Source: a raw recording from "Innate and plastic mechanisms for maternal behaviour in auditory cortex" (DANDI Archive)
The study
The authors image calcium in excitatory or inhibitory neurons of the auditory cortex of female mice while playing pure tones, recorded pup distress calls, or calls morphed to be faster or slower. They ask how much of the cortex's sensitivity to pup calls is innate, and how experience with pups and oxytocin shape it.

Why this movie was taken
It is one of many recordings collected to compare responses across call tempos, cell types and pup experience; this excerpt was not chosen for what it shows. In vivo two-photon imaging of the left auditory cortex of a virgin female (C57BL/6) co-housed with a mother and litter. Single grey panel: a calcium indicator (type not recorded) in inhibitory neurons; a cell brightens as calcium rises with firing. Pup calls with changed inter-syllable intervals were played; the session label includes 61f, listed as a prototypical call. Sound times are not stored, so brightening cannot be tied to a given call. Raw frames 328-561 of 2020, about 0.26 s apart, 58.62 s in all. A 5-frame running mean (1.3 s) and slight smoothing blur fast events; fine flickering grain is photon noise. Contrast is fixed; motion and bleaching are uncorrected. Scale not recorded; orientation may be rotated or mirrored.

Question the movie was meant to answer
Do inhibitory neurons change brightness while tempo-morphed pup calls are played, and if so which cells, when and how strongly?

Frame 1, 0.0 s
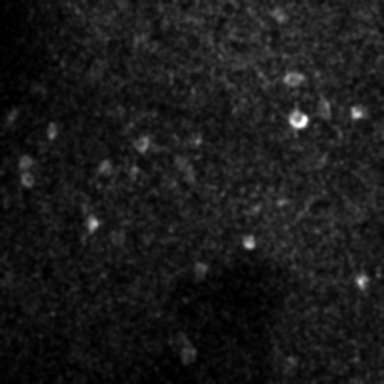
This patch of auditory cortex holds a sparse network of inhibitory neurons, about twenty of whose cell bodies rise above the dim background of fine processes. In cortex generally, such cells are driven by thalamic input and neighbouring excitatory neurons and release GABA back onto them, which limits how strongly and how long the circuit responds to each syllable. When an interneuron fires, calcium enters through voltage-gated channels and the indicator brightens, then fades over a second or so as calcium is pumped out. The experiment asks whether these cells follow pup calls whose syllables come faster or slower than normal, in a virgin female that has lived with pups.

At the start, most cells are dim, consistent with low or sparse firing. The brightest soma is a ring around a darker centre, because the indicator fills the cytoplasm and is largely kept out of the nucleus; short processes, probably dendrites, leave it. Several other somata are moderately bright. A single frame cannot separate firing from high indicator expression or resting calcium, so these levels are only a baseline. The dark zone low in the field is probably the shadow of an overlying blood vessel, where activity would be harder to detect.

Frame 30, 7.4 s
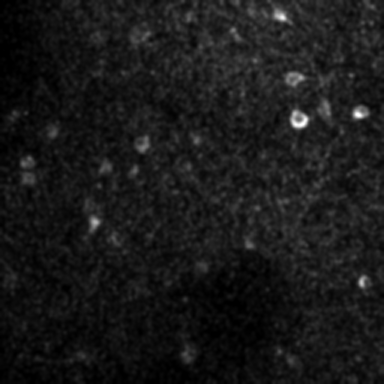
Individual inhibitory neurons are changing activity separately, with no sign of the network rising together. A soma near the side edge, on the far side of the dark zone, brightens between about 1 and 2 s and fades by 5 to 6 s, a fast rise and slower fall that suit a burst of spikes followed by calcium clearance. A cell near the top edge, barely above background at first, brightens within about 2.6 s and stays bright to 7.4 s. Calcium would normally clear sooner after a single brief burst, so it probably keeps firing or bursts repeatedly. The soma beside the dark zone does the opposite: it fades over the first 2.6 to 3.6 s and stays dim, so its starting brightness was probably the tail of an earlier calcium transient rather than high indicator expression.

The brightest ring-shaped cell changes little, which fits high expression or steady firing. Its neighbour toward the side edge is modestly brighter by 6 to 7 s, but its outline also changes, so a slight focus shift could contribute. Opposite changes in different cells argue against a uniform brightness artefact. They could reflect different call tuning, mutual inhibition or spontaneous activity; without sound times these cannot be separated.

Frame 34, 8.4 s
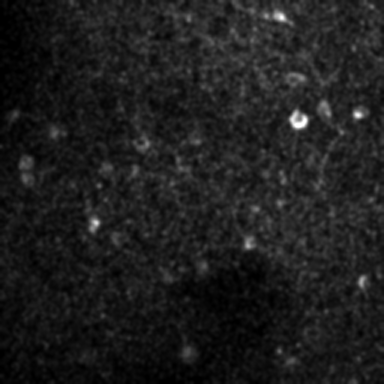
The fine inhibitory processes between the cell bodies brighten together across the patch, the first sign of shared activity. This neuropil begins to lift from about 7.7 s and is 20 to 25% above its resting level by 8.4 s. Most somata do not gain in proportion, so a change in laser power or detector gain is unlikely; calcium entering many dendrites and axons at once fits best. Among striatal cholinergic interneurons, a neuropil signal of this kind sums the spiking of many cells' arbors [PMC6338468]. A sound or a change in arousal could recruit them together.

The soma beside the dark zone starts to brighten from about 7.9 s, in step with the neuropil, so it probably fires as part of the same event. A thin curved process emerges below the elongated soma beside the brightest cell, probably its dendrite. Calcium could light it, but a small depth shift probably contributes: the ring-shaped soma above the brightest cell dims and flattens, a faint soma near the top edge disappears, and the brightest cell's ring opens on one side. The cell near the top edge stays bright, so it remains a candidate for sustained activity.

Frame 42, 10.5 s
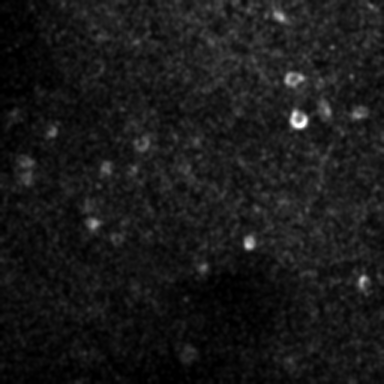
The shared activity in the neuropil peaks and ends, while the inhibitory neuron beside the dark zone keeps brightening. The neuropil is highest near 8.7 s, about 28% above rest, and is back to baseline by about 10.2 s. The soma climbs until about 9.7 s, roughly a second later, and then stays fairly bright. Firing recruited with the shared event would fit: thin processes fill and clear calcium faster than a soma, whose larger volume delays its peak. The soma's outline also becomes more compact, so better focus could still contribute.

The tissue is probably drifting back toward its earlier depth as well. The ring-shaped soma above the brightest cell regains a complete outline, most clearly by 10.2 s, while the brightest cell's open ring nearly closes. The soma toward the side edge changes from a compact bright spot to a broader, dimmer profile. The curved dendrite fades, which either lost focus or falling calcium would explain. The top-edge cell dims as the others refocus, which makes my earlier reading of sustained firing there less secure.

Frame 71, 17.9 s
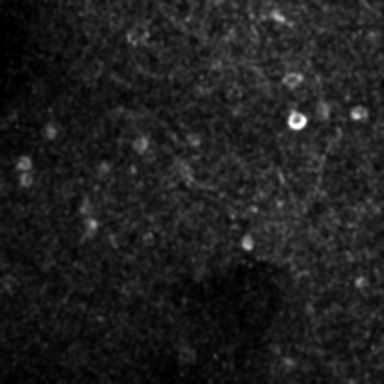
The fine inhibitory processes brighten together for a second time, about ten seconds after the first. The neuropil stays near rest until about 17.4 s, then is about 28% above it by 17.9 s, when several thin processes stand out. Calcium entering many arbors at once would do this, and its return at similar size suggests a repeating drive, perhaps a sound presentation. The paired somata at the opposite edge are sharper and the faint soma at the dark zone's margin is lost, so some depth shift accompanies it.

Between these two events, the soma beside the dark zone flares twice, near 12.5 s and again at 14.1 to 14.8 s, each time brighter than at 9.7 s, and falls to about half by 17.7 s. The side-edge soma rises with the first flare but is dim during the second, so refocusing explains the second less well and renewed firing is the better reading there.

The ring-shaped soma near the top edge, faint around 7 s and then lost, emerges fully between 11.8 and 13.1 s, stays complete at 14.3 s and is patchy by 16.6 s. A burst followed by clearance would fit, but so would a soma passing through the focal plane.

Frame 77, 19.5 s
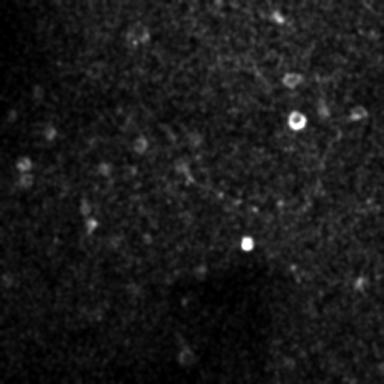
The inhibitory neuron beside the dark zone probably fires a strong burst, now the most convincing somatic activity in the movie. It starts to climb from about 18.2 s, rivals the brightest cell by 18.9 s and peaks near 19.2 s. Calcium entering faster than it is cleared would produce this rise. The averaging stretches a sudden onset over about a second, and the display is saturated, so neither spike timing nor peak size can be read. The soma also becomes rounder, so better focus may add to it, but the increase far exceeds that in earlier shifts.

The shared neuropil activity peaks just before, near 18.4 s at about a third above rest, and is almost gone by 19.5 s. The soma's peak therefore follows it by slightly under a second, as it did near 9 s, which suggests that this cell is recruited by whatever drives the neuropil. Most other somata do not brighten with it, so this is not a general gain change. A depth drift probably continues elsewhere: the side-edge soma dims to a partial outline while a process near the centre sharpens. Whether a call drove the event cannot be told.

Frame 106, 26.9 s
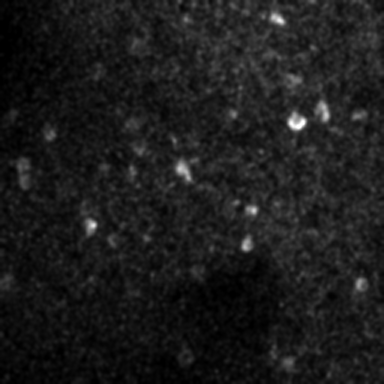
The burst in the inhibitory neuron beside the dark zone ends. Its soma falls from its peak near 19.2 s to a faint remnant by 22.0 s, as expected when firing stops and calcium is cleared. It stays faint at 24.3 s, when neighbouring somata regain their outlines, so lost focus alone is unlikely and the burst reading is strengthened. It brightens modestly again by 26.9 s.

The central soma, faint at 25.1 s, appears as a bright ring almost at once at 25.3 s and stays bright to 26.9 s. Since each image averages 1.3 s, calcium filling a cell should look gradual; a step like this is more likely a movement that brings the soma into focus, with firing possible but unproven. Early in the interval a beaded process runs from this cell toward a compact spot near the dark-zone soma. The spot brightens from about 24.6 to 26.9 s, and may be a bright stretch of that dendrite or a small cell lying on its path. A separate spot nearer the brightest cell peaks at 25.3 s and fades, perhaps a brief transient.

At 23.0 and 26.9 s the elongated soma sharpens while the brightest ring opens, so depth shifts recur. The top-edge cell also brightens at 23.0 s, further weakening my sustained-firing reading.

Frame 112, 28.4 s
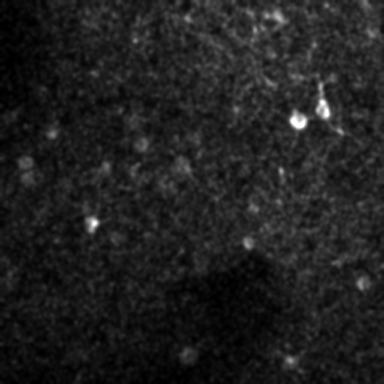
The fine inhibitory processes brighten across the patch for a third time, again about ten seconds after the last. The neuropil rises slowly from 26.9 s and faster after 28.2 s, to about a third above rest by 28.4 s. Within it, the dendrites of the elongated inhibitory neuron stand out: a straight process appears above its soma, with another segment below where the curved dendrite emerged earlier, and the soma brightens into a ring around its nucleus. Shared excitation with calcium entry would fit all of this, and spikes travelling back into the dendrites could add to it.

The tissue also shifts in depth, so the elongated cell's share cannot be separated cleanly. The side-edge soma and the one above the brightest cell are lost while the paired somata at the opposite edge become rounder.

The central soma drops abruptly between 27.6 and 27.9 s rather than fading as calcium would, which strengthens the view that its brightening was mostly a change of focus. The soma beside the dark zone dims from about 27.4 s, so it does not follow the neuropil this time.

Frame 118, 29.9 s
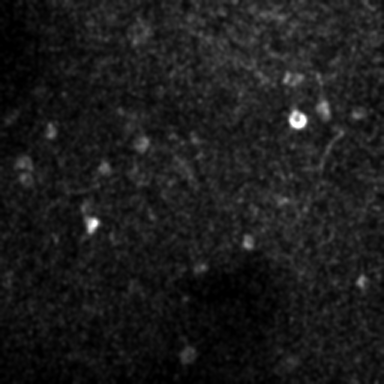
The third episode of shared neuropil activity peaks and collapses, and the multipolar inhibitory neuron below the paired somata brightens with it. The neuropil is highest near 28.9 s, about 50% above rest, and close to baseline by 29.9 s. The multipolar soma keeps climbing, saturates the display from about 28.7 s and peaks near 29.7 s. A soma peaking under a second after the neuropil is what the dark-zone cell did in the two earlier episodes, so different cells may be recruited each time. The soma beside the dark zone shows no new burst.

The elongated neuron's dendrite forks below its soma: the curved branch emerges from about 28.7 s and is clearest, with a straighter sister branch, around 29.2 to 29.4 s. Its soma stays bright until about 29.4 s, then drops sharply by 29.9 s, while the curved branch remains visible. Thin dendrites usually clear calcium faster than the soma, so a branch outlasting its soma suggests that the plane is also sweeping back through the cell. The brightest cell's ring closes, the soma above it and the side-edge soma reappear, and the faint soma at the dark zone's margin returns, all consistent with that shift.

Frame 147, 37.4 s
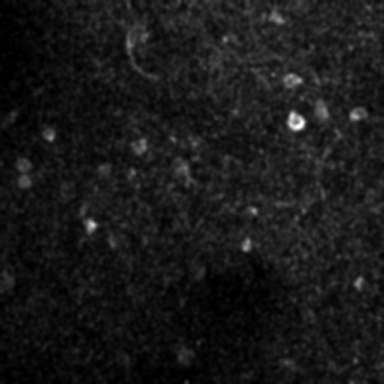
Neighbouring structures beside the dark zone probably show a brief rise in activity together, this time without a surge in the neuropil. A compact spot, absent at 32.5 s, appears by 33.8 s, peaks near 34.6 s and dims by 37.4 s. The soma next to it brightens and dims on the same schedule, more weakly than in its 19 s burst. The process base of the central neuron brightens at the same moment, and a thin process leads from it toward the spot, so the spot may belong to that neuron. Calcium entry through shared input would fit all three, but the elongated neuron's dendrite and the dark-zone margin soma fade meanwhile, so a depth shift may contribute.

The multipolar soma falls from its peak to near its earlier level by about 31 s, as expected when calcium clears after a burst. The soma on the far side of the dark zone peaks separately at 31.2 s, a candidate for independent firing.

The ring-shaped top-edge neuron reappears, then a long curved process beside it sharpens from 36.1 s as its soma fades, favouring refocusing over a burst.

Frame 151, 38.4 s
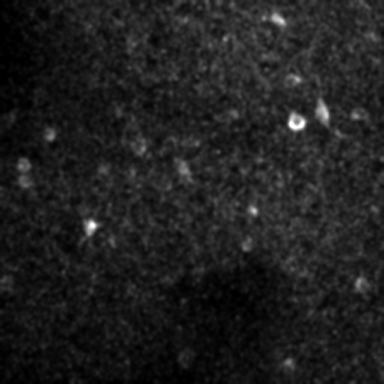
The fine inhibitory processes begin to brighten together a fourth time, about ten seconds after the third. The neuropil sits at rest until about 37.6 s, then lifts from 37.9 s and is about 30% above rest by 38.4 s. The regular return makes a repeating outside drive, such as sound presentation, more likely than chance spontaneous activity. The multipolar soma starts to rise in the same half second.

The tissue shifts in depth at the same time. The elongated neuron's soma changes little until 38.1 s, then by 38.4 s brightens and sharpens to tapered ends, with a thin process above and a short dendrite segment below, while the more distant part of its dendrite fades. The curved process near the top edge is lost, the side-edge soma and the one above the brightest cell dim, and one of the paired somata resolves into a ring. A burst could add to the abrupt somatic rise, but firing alone would not reshape these other cells. A body movement evoked by a sound could produce both the shift and part of the activity; sounds do evoke small, stereotyped movements in mice [PMC9905016].

The top-edge cell brightens modestly. The soma beside the dark zone is dim, with the compact spot near it still visible.

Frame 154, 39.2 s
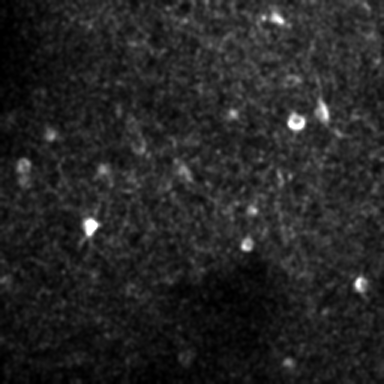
Several separated inhibitory neurons brighten almost together at the height of the fourth neuropil episode, the clearest shared recruitment of somata so far. The neuropil reaches about 57% above rest near 39.2 s. The multipolar soma leads, rising from 38.4 s and saturating the display soon after. The soma beside the dark zone and the one on its far side follow, most clearly from 38.9 to 39.2 s, and the top-edge cell and a spot between the central soma and the brightest cell join by 39.2 s. Common auditory or local excitatory drive, or a burst of arousal, could recruit such cells together, but the averaging makes their order uncertain.

The soma beside the dark zone keeps its compact ring outline as it brightens, which favours calcium entry over refocusing alone. The brightest neuron and the lower of the paired somata gain little, so the rise is selective rather than a gain change. The side-edge soma and the one above the brightest cell fade further, so a depth shift still contributes. The compact spot holds its brightness as its neighbour rises, so the two are not simply one cell.

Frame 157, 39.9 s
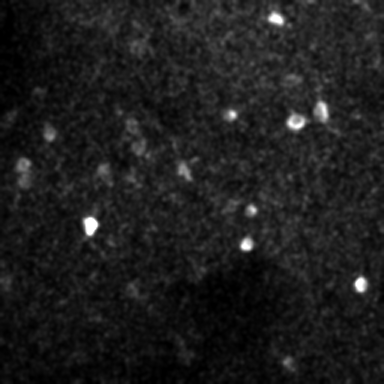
The shared neuropil activity is already fading, while calcium in the recruited inhibitory neurons reaches its peak. The neuropil drops from about 57% to 23% above rest between 39.2 and 39.9 s. Over the same time the soma beside the dark zone, the one on its far side and the top-edge cell keep brightening, and the multipolar soma stays saturated, so its peak is hidden. The spot between the central soma and the brightest cell also gains strength and now looks like a small soma. Somata lagging the processes by under a second fits calcium entering thin dendrites and axons first and clearing from them faster, although averaging extends the apparent rise.

The fading of fine processes near the centre and of the multipolar cell's branches is therefore partly the end of the neuropil event. The tissue remains shifted in depth too: several faint somata emerge as broad profiles and the elongated soma widens, so refocusing may add to some rises. The compact spot near the dark zone brightens with its neighbour but remains a separate, rounded profile.

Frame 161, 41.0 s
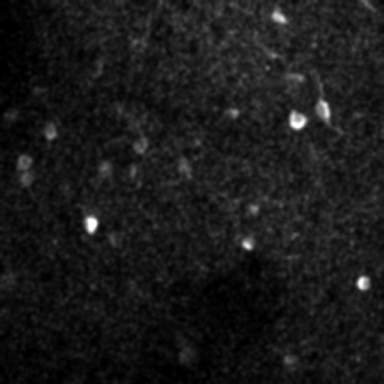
The shared rise in inhibitory activity is probably ending, with calcium clearing at different rates in different cells. The soma beside the dark zone, the compact spot next to it and the small soma between the central soma and the brightest cell are already dimmer by 40.4 s and keep fading. The soma on the far side of the dark zone declines later and less, leaving a partial ring by 41.0 s. The multipolar soma shrinks slightly but stays saturated, so it may still be firing or started from a higher calcium peak.

By 40.7 to 41.0 s the tissue shifts in depth again: the elongated neuron's dendrites reappear, the brightest ring opens and top-edge processes sharpen. This can deepen the fading, especially in the small soma, which flattens. Yet the multipolar and far-side somata stay bright as the view returns to something like that at 38.4 s, before their rise. That strengthens the shared-burst reading for those two cells.

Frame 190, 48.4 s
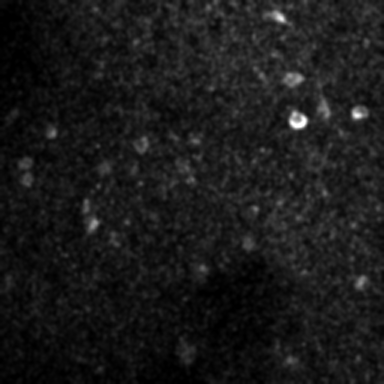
The shared rise in inhibitory activity ends, and calcium clears from the cells that took part. The multipolar soma leaves saturation by 42.2 s, falls further by 43.5 s and then stays moderately bright. The far-side soma also drops early, then levels off, while the soma beside the dark zone fades to a faint remnant. The soma above the brightest cell and the dark-zone margin soma gain clearer outlines meanwhile, so general loss of focus is unlikely. That strengthens the shared-burst reading, though the elongated neuron's fading dendrites show that depth drift contributes.

The side-edge soma then brightens steadily from 43.5 to 48.4 s. Refocusing probably brought it back, but it keeps rising after 47.1 s while the soma above the brightest cell dims slightly, so renewed firing may add to this. The top-edge cell, nearly lost at 43.5 to 44.5 s, returns by 47.1 s with an elongated outline. Given its history, focus is as likely as firing.

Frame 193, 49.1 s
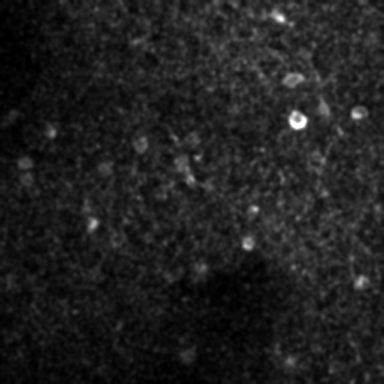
The fine inhibitory processes brighten together a fifth time, again about ten seconds after the last, and the neuron beside the dark zone begins another burst with them. The neuropil lifts from about 48.6 s and is a third above rest by 49.1 s. The dark-zone soma is faint until about 48.6 s, lifts slightly by 48.9 s and is clearly brighter, with a compact outline, by 49.1 s. Rapid calcium entry would fit, and averaging probably smears a sharper onset. Cell outlines across the field hold unusually steady through this episode, so neither rise is easily explained by a depth shift.

The small neighbouring profile brightens over the same interval, and so do the central soma and the base of its process, more gradually than in the step-like change near 25 s. Shared excitatory input to these cells is plausible. The multipolar soma does not change and the far-side soma rises only slightly, so the earlier shared rise is not being repeated across the same cells. The side-edge soma dims slightly, giving no further support to my suggestion of renewed firing there.

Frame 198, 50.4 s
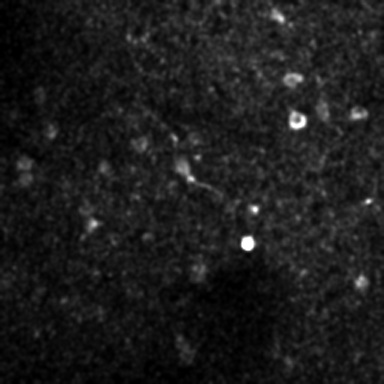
The inhibitory neuron beside the dark zone fires what is probably its strongest burst so far, just as the fifth neuropil episode peaks. The neuropil is highest near 49.6 s, about 43% above rest. The soma, still a dim ring at 49.1 s, climbs through 49.4 s and saturates the display by 49.7 s, where it stays to 50.4 s. Its position and size hold steady as its dark centre fills, so calcium entry, rather than refocusing, best explains the rise; saturation hides the peak and any early decline.

The central neuron probably joins it. Its soma and process base brighten until about 50.2 s while a long dendrite lights up, leading toward the small profile beside the dark-zone cell, which brightens on the same schedule. That profile may therefore be a bright stretch of the central neuron's dendrite, or a small cell on its path, rather than part of the dark-zone cell. A spot near the side edge appears too. The outlines of most other cells hold, so these rises look more like calcium than focus, although the side-edge soma dims. The brightest, multipolar and far-side somata show no matching burst, so the recruitment is selective.

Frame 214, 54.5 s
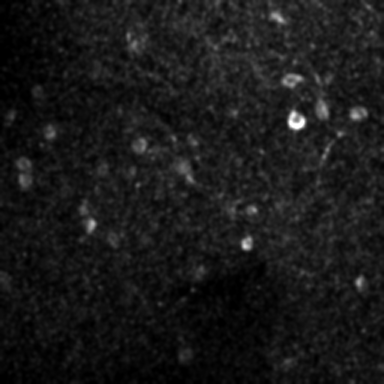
The burst in the inhibitory neuron beside the dark zone ends, and calcium clears from its soma gradually. The cell still saturates the display at 51.2 s, shrinks from about 51.7 s, and by 54.5 s is a smaller, uneven profile that remains well above its pre-burst level. This is slower than the decay after the 19 s burst, which probably reflects a larger calcium load or some continued firing. The small profile beside it dims sooner, mostly by 52.5 s, then levels off as a broader, rounded shape. A fine process would clear calcium faster than a soma, but the rounded shape suits a separate small cell, so whether it belongs to the central neuron stays open.

The central soma stays fairly bright while its dendrite is lost by about 52.5 s, as expected if calcium clears faster from the thin process, though lost focus could contribute. Later a depth shift is likely: the elongated neuron sharpens and its curved dendrite reappears by 54.5 s, as the brightest ring thins on one side. The small soma between the central soma and the brightest cell reappears as a short, curved profile at 53.0 to 54.0 s and then nearly goes, either a brief transient or part of that cell crossing focus.

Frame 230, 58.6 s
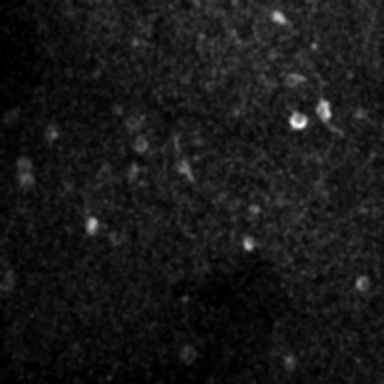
The tissue keeps moving through depth as the recording ends, and the neuropil stays at rest, so most of these changes reflect refocusing. The elongated neuron sharpens from about 55.8 s while its distal dendrite fades, returns by 56.6 to 57.3 s and fades again. At 56.6 s the dendrite's near segment links soma to bend, and by 58.6 s it joins the soma continuously, confirming that the curved process belongs to this cell. The central soma brightens briefly at 55.3 to 56.6 s as the elongated one sharpens, which again suits refocusing.

The soma beside the dark zone falls to a faint profile by 56.6 s, then recovers by 57.3 to 57.9 s. Renewed firing is possible, but its small neighbour and the side-edge soma dip and partly return on a similar schedule, so lost focus probably contributes. The multipolar soma brightens slightly from about 56.6 s and stays there as others fluctuate, making modest renewed firing plausible.

Overall, this minute shows five field-wide rises in the inhibitory neuropil about ten seconds apart, and with most of them a different few somata bursting, most often the one beside the dark zone. The spacing suggests a repeating drive such as sound, but none can be assigned to a call.

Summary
Inhibitory neurons in auditory cortex release GABA onto their neighbours and so limit circuit responses to sound; when they fire, calcium enters and the indicator brightens. Over this minute their fine processes brightened together across the patch five times, near 8.7, 18.4, 28.9, 39.2 and 49.7 s, by about 28 to 57%, each for roughly two to three seconds. Within or just after these episodes, different few somata burst. The soma beside the dark zone rose in four of the five, strongly at 18 to 20 s and most strongly at 49 to 51 s, peaking about a second or less after the neuropil. The multipolar soma joined at 29 and 39 s; the far-side and top-edge somata joined at 39 s; the central neuron and its dendrite probably joined at 50 s. Other rises fell between episodes, such as the dark-zone soma near 12.5, 14 and 34.6 s and the far-side soma near 2 s. The brightest ring-shaped neuron showed no clear burst, varying by up to about a quarter as its outline changed. Repeated depth shifts, strongest near 28 to 30 and 38 to 42 s, explain many other changes.

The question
The movie answers this partly. Inhibitory neurons do change brightness during the session, as a shared rise in their processes about every 10.2 s and as selective bursts in a minority of cell bodies. The shared rise is not a gain change, because most somata do not scale with it. Depth shifts do not explain it either: at 49 s cell outlines barely change, and after 39 s the neuropil recovers before the outlines do. Two other recordings from this mouse, one with unmodified calls, show rises with nearly the same spacing, though some are missing and others fall between; one from another mouse does not clearly show it. A regular sound presentation is therefore the likeliest drive, but without sound times no rise can be assigned to a call or tempo. Strength of the largest somatic bursts can be ranked only roughly, since saturation hides their peaks.

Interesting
1. The neuropil rises on a ten-second cycle. Sound could drive the inhibitory arbors directly, or through the small body movements that sounds evoke in mice [PMC9905016]; a neuropil signal can sum the spiking of many cells' arbors [PMC6338468]. Confidence is high for the cycle and moderate for sound as its source. Recovered stimulus times, video of the face and body, and trials without sound would test this.

2. Different somata burst in different episodes: the dark-zone soma skips the third, the multipolar soma joins only the third and fourth. Cells may prefer different call tempos, or respond unreliably to the same one. Confidence is low with five episodes. Sorting the full recording's repeats by call tempo, after motion correction, would test this.

3. The dark-zone neuron's calcium takes about 2.6 s to halve after its burst at 50 s, against about 1.8 s after that at 19 s. Longer firing or a larger calcium load could explain this. Confidence is moderate for the difference, low for the cause. Unsaturated raw traces with a second reference fluorophore, or simultaneous electrical recording, would separate firing, clearance and focus.

